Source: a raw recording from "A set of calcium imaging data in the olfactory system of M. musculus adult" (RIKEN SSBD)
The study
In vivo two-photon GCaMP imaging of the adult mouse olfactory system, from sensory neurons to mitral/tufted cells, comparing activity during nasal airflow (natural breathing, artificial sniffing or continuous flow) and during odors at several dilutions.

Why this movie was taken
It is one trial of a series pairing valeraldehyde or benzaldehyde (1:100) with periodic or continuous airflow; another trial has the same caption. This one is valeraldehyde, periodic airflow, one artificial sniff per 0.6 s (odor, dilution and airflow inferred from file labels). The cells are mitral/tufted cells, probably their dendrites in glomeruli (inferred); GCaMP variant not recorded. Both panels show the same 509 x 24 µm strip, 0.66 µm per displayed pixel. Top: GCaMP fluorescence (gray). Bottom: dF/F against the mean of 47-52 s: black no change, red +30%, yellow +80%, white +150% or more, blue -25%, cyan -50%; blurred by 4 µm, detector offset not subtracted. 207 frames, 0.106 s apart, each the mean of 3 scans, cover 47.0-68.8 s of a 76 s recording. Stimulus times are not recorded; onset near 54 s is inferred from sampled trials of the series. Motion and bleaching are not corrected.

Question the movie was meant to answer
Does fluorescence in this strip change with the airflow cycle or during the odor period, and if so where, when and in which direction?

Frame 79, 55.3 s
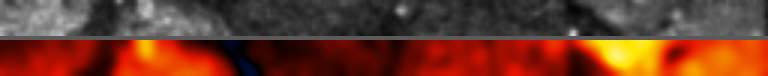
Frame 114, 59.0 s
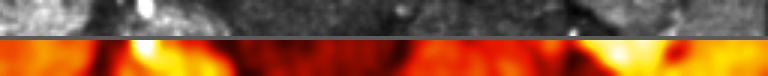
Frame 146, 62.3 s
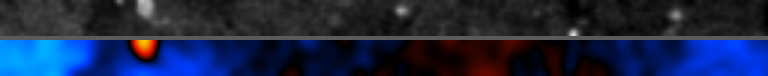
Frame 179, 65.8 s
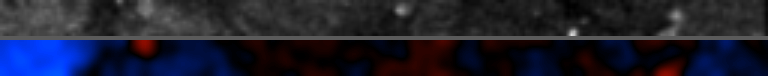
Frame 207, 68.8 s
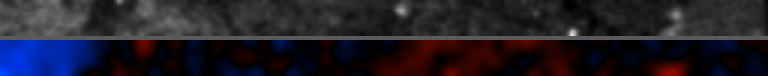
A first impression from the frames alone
Airflow-driven glomeruli show opposite after-effects of the same odor: one overshoots while two stay depressed. Seen: at 61.3 s both ends and the neighbour are below their means. The opposite end is 15-20% above its mean by 63.2 s and peaks near 30% from 64.4 to 65.6 s, above its clean-air ~20%. In the same frames the brightest patch reaches only about its mean to +10%, and the neighbour is below its mean at 63.7-64.4 s. Inference: the after-effect is set per glomerulus, so it cannot be a simple change in airflow or laser power. Post-odor facilitation, residual odor on one receptor type, or disinhibition by depressed neighbours could raise the opposite end.

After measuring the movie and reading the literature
Same odor, opposite after-effects in smell glomeruli
After about six seconds of one odor, one of three airflow-driven spots in a mouse's olfactory bulb responds more strongly than before to clean-air sniffs while the other two respond more weakly, in both of the two trials of that kind.

In this mouse, clean-air sniffs drive three regions of the strip: the bright patch at the left, its dim neighbour and the right end. Valeraldehyde excites all three. Afterwards they part ways: 1 of 3 overshoots and 2 of 3 stay depressed, in 2 of 2 trials. What is not tested comes first: odor at the nose was not measured, so residual odor is not excluded, and the cause is open.

All three regions fall below baseline just after odor. From 63 s the right end's sniff peaks pass their earlier height, reaching 28% against a pre-odor maximum of 20%, and stay at 22-26% to the end of the movie. Its troughs return to their old level. What grew is the response to each pulse: 18.3 to 22.1 here and 18.0 to 21.1 in the repeat, 126. The bright patch and neighbour lose amplitude in both trials. A cell on the right end's border gains most.

Could the recording have made this? A constant sniff waveform sampled and averaged the same way changes amplitude by at most 8%; the gain is 17-21%. Every right-end block gains, and the gray panel agrees. Motion is small. Opposite signs in the same frames exclude a global change in light or flow. Out-of-plane light cannot be excluded.

With continuous flow, valeraldehyde excites the right end by 69%, yet it then stays 7-17% below baseline in 2 of 2 trials. There is thus no tonic after-glow, although those trials contain no air pulses to test. The largest valeraldehyde responder of the seven regions measured shows no gain, and sniff phase shifts the opposite way from the shift during odor. These points weaken residual odor without deciding.

Several results limit the claim. After benzaldehyde in 123, right-end and bright-patch amplitudes both fell by 25-30%, although that odor barely excited the right end and lowered the bright patch; airflow responses can change without the region's own excitation. Pre-odor amplitude there was half that of the valeraldehyde trials. Fine amplitude-change maps match poorly between repeats (0.17). The right end's mean rises only 1-3%.

I infer a glomerulus-dependent change in the pulse response. The first reader's statement that the after-effect differs by glomerulus holds for these three regions; the mechanisms offered are not separated. The nearest paper opened, PMC8059884, shows facilitation and adaptation by glomerulus during odor; the gain to clean-air sniffs afterwards, beside depressed regions, was not found in the passages read. The source paper could not be opened. A gas sensor at the nose and sensory-axon imaging would decide.

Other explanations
1. Residual odor inhaled with each pulse, plus recovery from adaptation, about 30%.
For: periodic flow may flush the nose less well than continuous flow; decaying odor with recovering sensitivity can make a hump; a sensitive receptor type could show it alone.
Against: x 600-655, the region with the largest valeraldehyde response of the seven measured in the periodic trials (about +85%), shows no gain (5.0 to 5.5, 5.4 to 5.4; mean about -3%). Right-end phase advances during odor (-11, -12 deg) but is slightly delayed after (+7, +4 deg). Weak odor could itself be late, so this is not decisive.

2. Disinhibition by depressed neighbours, about 8%.
For: they are depressed at the same time.
Against: about 350-450 um away and the middle regions barely change. Cannot be tested directly.

3. Spill from the right-border cell or a few dendrites, about 5%.
For: that cell gains most; the mean change is streaky.
Against: 100% of right-end pixels (127 and 126) and 5 of 5 blocks gain amplitude.

4. Motion, focus, bleaching, sampling or a global airflow change, about 2%.
Against: whole-strip shifts 0.15 px or less; opposite signs in the same frames; a simulated constant waveform changes amplitude by at most 8%.

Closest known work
Nearest: PMC8059884 (opened), glutamate and calcium imaging of mitral/tufted dendrites. Same: patterns differ by glomerulus and odor, including facilitation, adaptation, suppression and slow return after odor. Differs: its facilitation builds during odor inhalations. Left as new: larger clean-air sniff responses after odor in one glomerulus beside weaker ones in others.

PMC4585128 (opened): 30 s of odor lowers later odor responses for minutes, mainly through the periphery. Resembles the depressed regions. Differs: tests odor, not clean air; no overshoot in the passages read.

PMC8369031 (opened): adaptation review; two sensory neurons differ in paired-pulse attenuation. Differs: no gain above baseline in the passages read.

PMC3578271 (opened): juxtaglomerular offset responses. Differs: transient, not a sniff-locked gain building over seconds.

PMC13116878 (opened): glomerulus-specific basal and airflow-related activity. Differs: no short after-effect in the passages read.

PMC7378796 (opened): sniff-locking. Differs: no after-odor change in the passages read.

PMC4672005 (opened): adaptation over odor sniffs. Differs: not clean-air sniffs after odor in the passages read.

PMC8275716 (opened): no match for the words searched.

From memory, not opened: Patterson et al. 2013 PNAS, odor 'afterimage'.

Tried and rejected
- Single frames: the named frames fall at different sniff phases, so per-cycle peaks and fits were used.
- Sampling and averaging: each frame is the mean of 3 scans, about 5.6 frames per sniff. 300 simulated constant waveforms gave amplitude changes of -7.8 to +7.5% and peak changes of -14 to +12%. Observed: +21% and +17% amplitude; highest peak 28 vs 20 and 25 vs 20.
- Blur and projection: one plane with a 4 um blur. Spill from the border cell is possible nearby, but all blocks to x 760 gain. Light from other depths cannot be excluded.
- Excerpt: the movie stops at 68.8 s of 76 s, so the end of the effect is unseen.
- Offset: scales dF/F at a pixel, cannot reverse its sign (inference); gray panel agrees.
- Motion: whole-strip shift 0.15 px or less. Landmark centres moved up to 0.49 px (about 0.3 um); the larger shift is beside the cell that brightens. Whole-strip estimate failed in 123; landmarks there moved 0.43 px or less.
- Against or neutral: pixel-wise amplitude-change maps in the right end correlate weakly between trials (0.17; mean-change maps 0.94). In 123 right-end amplitude fell without odor excitation. Also in 123 the neighbour, after suppression to about -40%, showed larger sniff amplitude at a very different phase (6.1 to 12.9, then 5.3), but its 2-cycle test was not significant (p=0.257).

